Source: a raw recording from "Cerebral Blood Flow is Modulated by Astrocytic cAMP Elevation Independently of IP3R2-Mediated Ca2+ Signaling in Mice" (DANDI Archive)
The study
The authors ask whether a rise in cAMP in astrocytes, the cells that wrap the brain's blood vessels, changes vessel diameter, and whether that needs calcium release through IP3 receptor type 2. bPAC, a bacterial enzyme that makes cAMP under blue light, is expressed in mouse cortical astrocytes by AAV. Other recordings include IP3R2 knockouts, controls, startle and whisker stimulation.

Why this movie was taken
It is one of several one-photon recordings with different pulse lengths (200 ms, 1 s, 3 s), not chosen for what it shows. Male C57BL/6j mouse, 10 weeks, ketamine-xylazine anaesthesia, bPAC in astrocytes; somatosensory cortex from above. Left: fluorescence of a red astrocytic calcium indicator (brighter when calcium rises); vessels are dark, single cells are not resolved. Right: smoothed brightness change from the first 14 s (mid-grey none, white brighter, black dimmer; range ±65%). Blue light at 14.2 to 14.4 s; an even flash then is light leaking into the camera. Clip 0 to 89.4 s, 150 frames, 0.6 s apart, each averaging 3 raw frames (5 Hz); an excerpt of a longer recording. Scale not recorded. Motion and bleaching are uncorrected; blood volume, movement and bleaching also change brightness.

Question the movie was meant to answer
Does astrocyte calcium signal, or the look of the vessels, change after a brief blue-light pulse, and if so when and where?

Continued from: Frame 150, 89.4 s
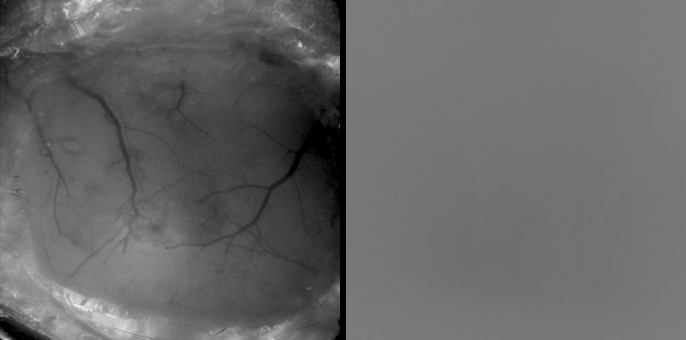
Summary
Astrocytes ensheathe cortical vessels, and in other work IP3 receptor type 2 releases calcium from their endoplasmic reticulum, while cAMP is a separate messenger that can sensitise those receptors [PMC5471599]. Here a 200 ms blue pulse should make bPAC produce cAMP in many astrocytes at once. For 14 s beforehand their pooled calcium signal was steady. By 15.0 s, after the light ended, it was about 7% up on average, then climbed in the dark, most steeply up to 15.6 s, to about 45% at 16.2 s and a peak of about 55% near 17.4 s. The site below the central vessel's terminal branches exceeded the +65% display limit. Tissue rose nearly together, without a travelling front. The signal fell to about 46% at 19.2 s, 26% at 22.8 s and 17% at 30.6 s, as expected if uptake and extrusion outpaced release. After about 36 s the slow tail quickened instead of fading, and the signal passed through baseline first in the upper cortex and around the left trunk (47-49 s), last toward the right vessel (57-58 s). It levelled off 6-7% below baseline, which a calcium undershoot or extra blood could explain; steady bleaching fits poorly, since there was no drift before the pulse and the dip stopped deepening. No second surge occurred, and surface vessels kept their visible calibre.

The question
The movie answers partly. The astrocyte indicator signal clearly changes after the pulse: it rises from 15.0 s across most of the exposed cortex, most strongly below the central vessel's terminal branches, peaks near 17.4 s, and returns to baseline in about 30-40 s (16.8, 25.2 and 47.4 s). Growth in the dark argues against leaked light and favours calcium, although blood volume also affects brightness. The vessels show no resolved change: the main trunks kept their apparent width to within about 1% throughout, where a 3% change should have shown, and the brief disappearance of the lower branches near 16.8 s was glare. Smaller changes, capillaries and deeper arterioles would escape this view. Without a control or knockout, bPAC dependence and the IP3R2 route remain untested.

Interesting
First, calcium keeps rising after the light ends and peaks about 3 s after the pulse. In neurons, a cAMP-gated current peaked 1.2 s after the start of a brief bPAC flash and halved only 10 s later [PMC8522238]. The lag here could reflect cAMP accumulation, self-amplifying release or recruitment of more astrocytes, and the early fall could reflect store depletion, channel inactivation or strong clearance. The time course is clear; its cause is a guess. Two-photon imaging with a cAMP sensor, in wild-type and IP3R2-knockout mice, would separate these.

Second, the recovery has two parts: a shelf until about 36 s, then a quicker fall that crosses baseline region by region over some ten seconds and ends in a stable dip (57.6, 80.4 s). Recordings of two other mice given the same pulse in this dataset also end 6-9% low. An end to residual release followed by a calcium undershoot, or a slow rise in blood volume, could do this. The staggered dip is clear; its cause is not. Simultaneous haemoglobin imaging and a calcium-insensitive red fluorophore would decide.

Third, a patch beside the central vessel's terminal branches responds slightly less than its surroundings (about 60% at 16.8 s), and late in the clip a faint darker crescent lies just below it, on the tissue that had responded most (80.4, 89.4 s). Fewer responsive astrocytes or overlying blood could explain the patch; a larger undershoot or local blood could explain the crescent. I am confident that both are there, much less of why. Repeated pulses, haemoglobin imaging and expression histology would help.

